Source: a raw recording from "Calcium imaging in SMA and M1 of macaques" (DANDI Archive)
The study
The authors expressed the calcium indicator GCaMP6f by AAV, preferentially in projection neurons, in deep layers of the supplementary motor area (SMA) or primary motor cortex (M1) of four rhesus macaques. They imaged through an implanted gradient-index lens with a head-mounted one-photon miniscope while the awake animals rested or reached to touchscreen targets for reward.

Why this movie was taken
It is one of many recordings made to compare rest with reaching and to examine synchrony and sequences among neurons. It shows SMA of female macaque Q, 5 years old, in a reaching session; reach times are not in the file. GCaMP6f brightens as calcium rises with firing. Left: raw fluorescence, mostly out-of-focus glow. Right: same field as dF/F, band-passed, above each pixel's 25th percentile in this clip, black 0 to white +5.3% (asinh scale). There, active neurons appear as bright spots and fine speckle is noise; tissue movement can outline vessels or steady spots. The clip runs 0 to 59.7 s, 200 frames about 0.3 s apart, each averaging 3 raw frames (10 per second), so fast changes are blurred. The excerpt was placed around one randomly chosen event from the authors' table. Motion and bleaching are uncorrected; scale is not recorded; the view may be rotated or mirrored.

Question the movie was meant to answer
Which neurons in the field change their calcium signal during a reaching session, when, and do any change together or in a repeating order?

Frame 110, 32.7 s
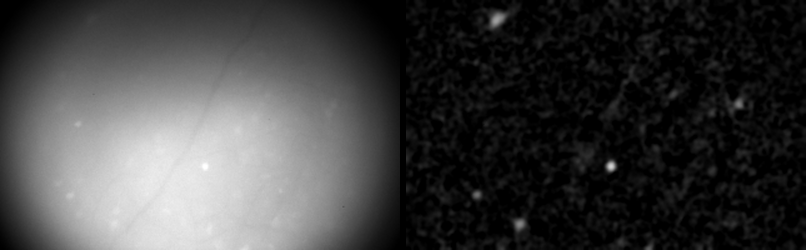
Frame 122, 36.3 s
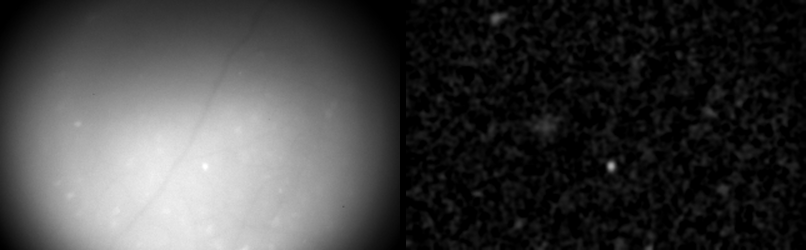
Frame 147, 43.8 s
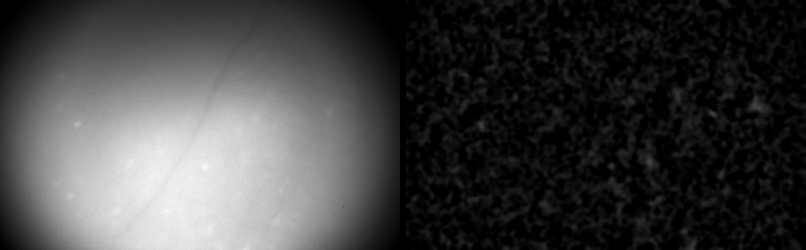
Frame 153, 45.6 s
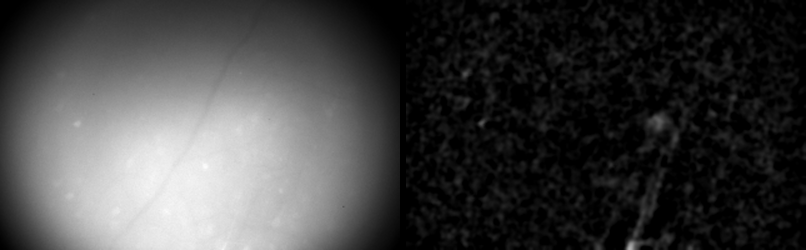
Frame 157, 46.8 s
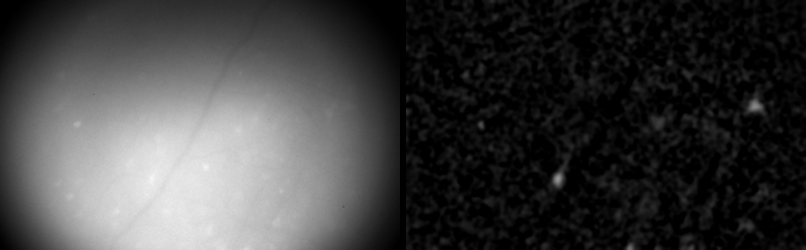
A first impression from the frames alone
A local order appears twice: the small source leads the neighbouring dendrite-bearing soma, at the spot where that soma's upper arm later lights up. Frames: the small source is up at 31.8-32.7 s and the soma beside it appears from about 33.3 s. The small source is visible again from about 53.4 s and the soma becomes distinct at 55.8 s, then very strong. By 57.3-59.7 s the soma's upper arm covers the position the small source held at 0.0, 32.4 and 54.6 s. The notes conclude that no order clearly repeats, but this two-cell order does, with lags of one to a few seconds. Inference: either a small separate cell repeatedly leads its neighbour, or the source is a dendritic segment of that neuron with local calcium before somatic firing. The source alone at 0.0 s, with no soma response, fits a separate cell or a local dendritic event that failed to recruit the soma. Two repeats could be chance.

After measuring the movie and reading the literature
One bright cell twice brightens before its neighbour
A small bright body touching a larger neuron brightened 1.5 and 2.7 seconds before it in two episodes, but the body looks like a separate cell, only two of the neuron's four detected rises followed it, and two repeats in one minute are too few to show a fixed order.

What was not tested comes first. The order needs a full-session onset analysis and the anatomy needs depth; neither is possible from a 60 s one-photon clip, and the pair could not be identified in two of two other movies of this animal.

Near the right margin a small source (S) touches a multipolar neuron (A), beside a third cell (B). The reader's timing is real. S rises at 31.8 s and A at 33.3 s; S rises again at 53.1 s and A at 55.8 s. The times hold in nine of nine footprint choices and show in the undemixed raw panel. Averaging three raw frames limits timing to about 0.3 s, too little to create lags of 1.5-2.7 s. Excerpting could matter more: the clip starts with S already lit, ends with A still rising, and was chosen around one event, so the small counts may not represent the session. Projecting depth onto one plane could make separate cells look joined. The percentile baseline and band-pass were checked against the raw panel.

The arm claim fails. A's upper arm lies near 150 degrees and S at 63 degrees. As the soma brightened by 32 units, its three visible arms gained 2.5-4.7 at S's distance, whereas S gained -0.1. S also has its own resting body, divided from A by a shallow but reproducible dip. It is most likely a separate cell; its short tail and the contact keep a small doubt.

The order is weak. Two of three S onsets were followed by A, and two of four A onsets were preceded by S. S was active at 0 s and 13 s without a clear A event. A faint rise at A's site at 29.7-31.2 s preceded S, though it is broader than A and may be partly out of focus. The cross-correlation is flat around zero. The pair taken alone would reach two hits by chance in 2-5% of placements, but it was picked after being seen; among neighbours, one repeated order is ordinary (p 0.50), as is the whole-field count (p 0.17). In the pair's favour, S was the only one of 18 sources to precede both main A onsets within 3 s.

A cell about 255 px away follows S (r = 0.78), so S's activity is shared beyond this corner, loosely: that cell also fired at 48-52 s without S. A common task or arousal drive is a guess; reach times are missing.

The nearest paper opened is the source, PMC12192352, which reports co-active pairs and ordered sequences in this animal's SMA without preference for neighbours, and asks for four repeats in ten minutes. Only the description of this pair is left as new.

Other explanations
1. S is a dendritic segment of A with local calcium before the soma. For: touching, short tail, shallow dip; isolated branch events that outlast others by seconds exist in mouse. Against: S gains nothing while A's 3 of 3 visible arms brighten with the soma; own resting body; soma-like width. A saturated or out-of-plane branch cannot be excluded. About 0.07.
2. A separate cell that truly leads A. For: 2 leads; chance of 2 hits for this pair alone 2-5%; only 1 of 18 sources precedes both main A onsets. Against: the pair was picked after seeing it; A-site rise at 29.7 s before S; S at 13 s and 0 s without a clear A event; flat cross-correlation; p 0.50 among neighbours. About 0.12.
3. Motion, focus or processing artefact of the leads. Against: motion under 0.5 px, regressors included, same in the raw panel. About 0.03 for the two leads; the weak 29.7 s signal could partly be out-of-focus light, and A's 46.2 s detection falls in a stretch of motion change.
4. Halo of B. Against: S rises while B falls at 53 s and rises at 32 s with B silent.

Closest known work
PMC12192352 (opened): nearest. Same data; recurring ordered sequences of two or more cells, and co-active pairs, irrespective of distance. Differs: session-level statistics, no named touching pair. Left as new: only the description of this one pair.
PMC6821494 (opened, passages): mouse motor cortex two-photon; most dendritic transients coincide with global events, isolated branch events rare but can outlast others by seconds. Differs: resolved dendrites, other species.
Abstracts only: PMC8211867 (macaque motor cortex dendritic signals, two-photon), PMC6974354 (strong soma-dendrite coupling in mouse V1 layer 5), PMC6510340 (sequential firing in non-human primate M1 in sleep).

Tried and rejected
Motion registration and motion regressors: lags unchanged. Gaussian versus late-A footprint: same traces. First automatic pair search missed S because A's footprint absorbed it and so returned 0 neighbour pairs in the main movie; repeated with S added it returns 1, p 0.50. My earlier statement that the distant cell (91,18) leads A with nearly the same lags is withdrawn: it holds with the first detector (31.8, 53.7 s) but not with the second (31.5, 51.6 s). Matching the pair to movies 161 and 162 gave inconsistent shifts.

